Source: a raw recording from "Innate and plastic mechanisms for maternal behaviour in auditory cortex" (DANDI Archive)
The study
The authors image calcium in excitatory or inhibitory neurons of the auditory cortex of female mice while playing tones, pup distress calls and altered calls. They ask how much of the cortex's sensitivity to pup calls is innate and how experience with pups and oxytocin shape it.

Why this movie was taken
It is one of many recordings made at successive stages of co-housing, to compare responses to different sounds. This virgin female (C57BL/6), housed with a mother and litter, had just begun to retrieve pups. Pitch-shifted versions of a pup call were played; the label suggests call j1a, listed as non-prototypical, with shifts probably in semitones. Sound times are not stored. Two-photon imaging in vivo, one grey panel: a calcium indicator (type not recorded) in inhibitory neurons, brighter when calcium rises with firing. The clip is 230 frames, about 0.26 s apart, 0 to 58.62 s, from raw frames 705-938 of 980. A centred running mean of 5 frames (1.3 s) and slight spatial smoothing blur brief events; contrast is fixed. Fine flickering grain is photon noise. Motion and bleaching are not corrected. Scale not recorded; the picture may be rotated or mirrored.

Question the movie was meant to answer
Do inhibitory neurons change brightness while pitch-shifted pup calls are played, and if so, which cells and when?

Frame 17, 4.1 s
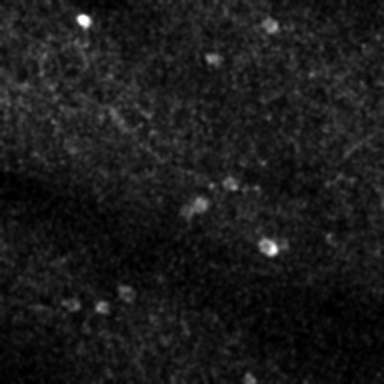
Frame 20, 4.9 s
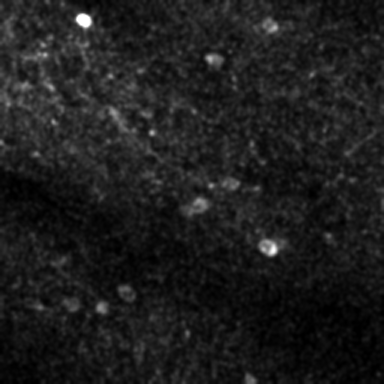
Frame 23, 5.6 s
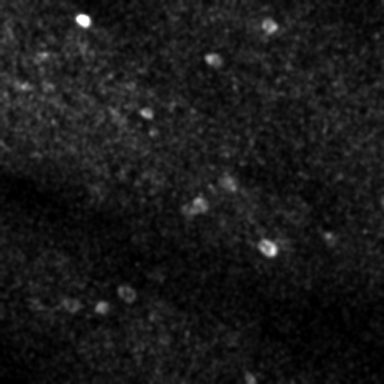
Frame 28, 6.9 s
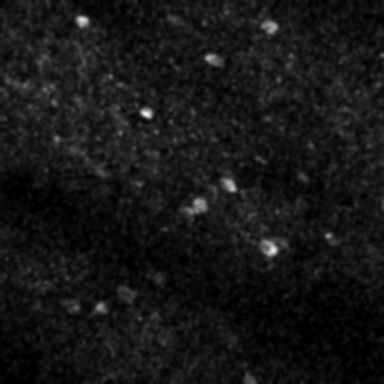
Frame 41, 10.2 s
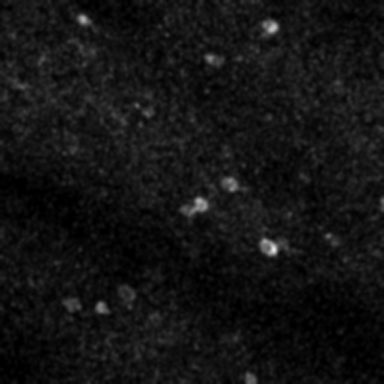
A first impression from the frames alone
A local soma-plus-neuropil event recurs only at certain turns of a possible sound cycle. Seen: the edge soma and beaded neurites on its side brighten together near 5 s, again near 36 s with a similar neurite pattern, and weakly near 56 s. The notes report almost no rise near 15, 25 or 46 s. The spacing is about three turns and then two turns of the 10.2 s cycle seen in another recording from this mouse. Inference: a labelled interneuron and nearby neurites are driven by some pitch shifts and not others, so inhibition here would be locally tuned rather than a blanket response. The decline from 5 to 36 to 56 s could also be adaptation or different shifts. Three events in one clip do not prove a cycle.

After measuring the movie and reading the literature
Corner patch answers some sound slots, skips others
In one clip, one inhibitory neuron of 15 and the labelled fibres around it lit up together at three of six times when a pup call was probably played, but the order of sounds is not stored, so we cannot say that the pitch of the call decided which ones.

What could not be tested comes first: the order of sounds is not stored, so nothing here shows that pitch decides the response.

In auditory cortex, inhibitory neurons may answer sounds as a blanket or in patches. This clip, from a virgin female that had just begun to retrieve pups, shows a patch. One interneuron of 15, near the field's edge, and the labelled fibres around the upper left brighten together at 4.9 s, at 36 s and weakly at 56 s, and hardly at three evenly spaced times between. The patch is graded across the field. Its map is alike in the first two events (r 0.66) and only weakly so in the third (0.26-0.30). Motion, focus, bleed into the soma, and frame averaging do not explain it; the averaging blurs onsets, and the fixed contrast clips the first peak.

The suspected sound cycle gains support. Two recordings, from this mouse and from another, show neuropil rising at raw frame numbers that are multiples of 40, or 10.24 s. The clock is clear in those two, weak in one more, and not first in two others. Laid unadjusted over the main clip, it places the three neuropil events 6, 6 and 5 frames after a tick. Searching all 15 cells and 40 phases, no cell at another phase matches the edge cell, about 1 in 40. But 14 of 15 cells ignore the clock, the edge cell also has smaller off-clock bumps, and another statistic ranks it third rather than first. That the ticks are sounds is inference.

So the patch is probably sound-driven and answers 3 of 6 sounds. Adaptation alone fails: the neuropil is as strong the second time as the first, with two silent ticks between. Ongoing activity covers one silent tick, but not the one before it. What remains are pitch and the known tendency of auditory cortex to recruit different cells on each repeat. The label names three shifts, yet a fixed rotation does not fit, grouping ticks by cell pattern did no better on the clock than off it, and in the other pitch recording from this mouse all five scorable ticks respond. 'Locally tuned inhibition' is not demonstrated.

This is a new case of a known kind. Stimulus-driven neuropil patches are described in visual cortex, selective responses to calls in auditory cortex, and inhibitory tuning to calls is the source study's subject, though its text could not be opened. A second interneuron follows the edge cell in both large events, but by unequal delays.

Deciding test: fold all 980 raw frames on 40 and sort by the stimulus log.

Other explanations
1. Variable response to the same sound: about 25%. For: different ensembles on each repeat are known in awake auditory cortex (PMC12685297); ongoing activity is large here; event 3 is weak. Against: the index is near zero in 3 slots and large in 2. Not excluded without the log.
2. Adaptation alone: about 5%. For: soma 2.14, 1.48, 0.59. Against: neuropil 6.2 then 5.9 with two silent slots between.
3. State gating or masking: about 12%. For: many cells are high from about 19 to 29 s, covering the 23.8 s slot. Against: the 13.6 s slot precedes that state. No measure of arousal or movement exists.
4. Spontaneous events that coincide with the clock: about 12%. For: three events, off-clock soma bumps, 14 of 15 cells off the clock. Against: about 1 in 40 after searching all cells.
5. Motion, focus, lamp or display: under 3%. Shifts stay within about 1.6 px and do not jump. A separate field-wide step at raw 834-840 raises even the dark corner, just before event 2; it is not left-sided, so it cannot make the patch, but it disturbs the baseline of that slot.
6. Processing: under 3%. A 5-frame mean cannot make a 40-frame spacing or a left-sided map. It does blur onsets by up to 2 frames; fixed contrast clips event 1; the excerpt covers 6 of about 24 slots; phases assume the stated raw-frame range.
7. Neuropil bleed into the soma: under 3%.

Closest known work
Nearest opened: PMC5519560: two-photon neuropil patches in mouse V1 are stimulus-driven, more reliable than nearby somata, and coherent over at least 200 micrometres. Same: stimulus-driven neuropil with local somata. Differs: vision, interneurons excluded. Left as new: only the instance, one patch labelled in inhibitory neurons in auditory cortex at first retrieval, answering 3 of 6 slots.
- PMC7677212 (not openable; abstract through the record): same data; inhibitory tuning to call tempo changes with experience. Differs: tempo, population level.
- PMC11538960 (opened): most layer 2/3 auditory cortex cells in young mice respond to one syllable only; developmental, not pitch-shifted.
- PMC12685297 (opened): repeats of a tone recruit different ensembles; supports rival 1.
- PMC5128782 (opened): pup calls suppress low-frequency regions in maternal mice; electrophysiology.
- PMC7275866 (opened): units, including Off responses, tuned to call pitch trajectories.
- PMC4460767 (opened): auditory VIP cells are intensity-selective and delayed by about 10 ms.
- PMC7269667 (opened): neuropil alters apparent tuning.
- PMC5830453 (opened): natural-sound responses are sparse and vary among neighbours.

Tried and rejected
- Every-third-slot rule (three shifts in fixed order): slots 18 and 21 fit, 23 does not.
- Grouping slots by cell pattern as a proxy for sound identity: 800/880 and 840/960 in 15980914 looked alike (0.76, 0.79), but with 40 regions (0.44, 0.54) the statistic ranks 10 of 40 on the clock, and 7 and 5 in two other movies. Not used as evidence.
- Field-wide median neuropil in the main clip: phase 0 ranks 14 of 40. The same test ranks phase 0 first in three other movies, so it can find a case.
- First per-slot amplitude test in the main clip: edge cell and left neuropil each rank 3 of 40, ring 1; the rise-based test ranks the edge cell 1. The result thus depends somewhat on the statistic.
- Other somata: 14 of 15 show no preference for phase 0; many instead rise near phase 30-33, unexplained.
- Local-contrast test across six movies: phase 0 ranks 4, 4, 7, 23, 5, 1; suggestive only.
- Autocorrelation of main neuropil: weak peaks at 38 and 77 frames, and one at 68.
- Follower cell as a fixed one-second relay: lags unequal.

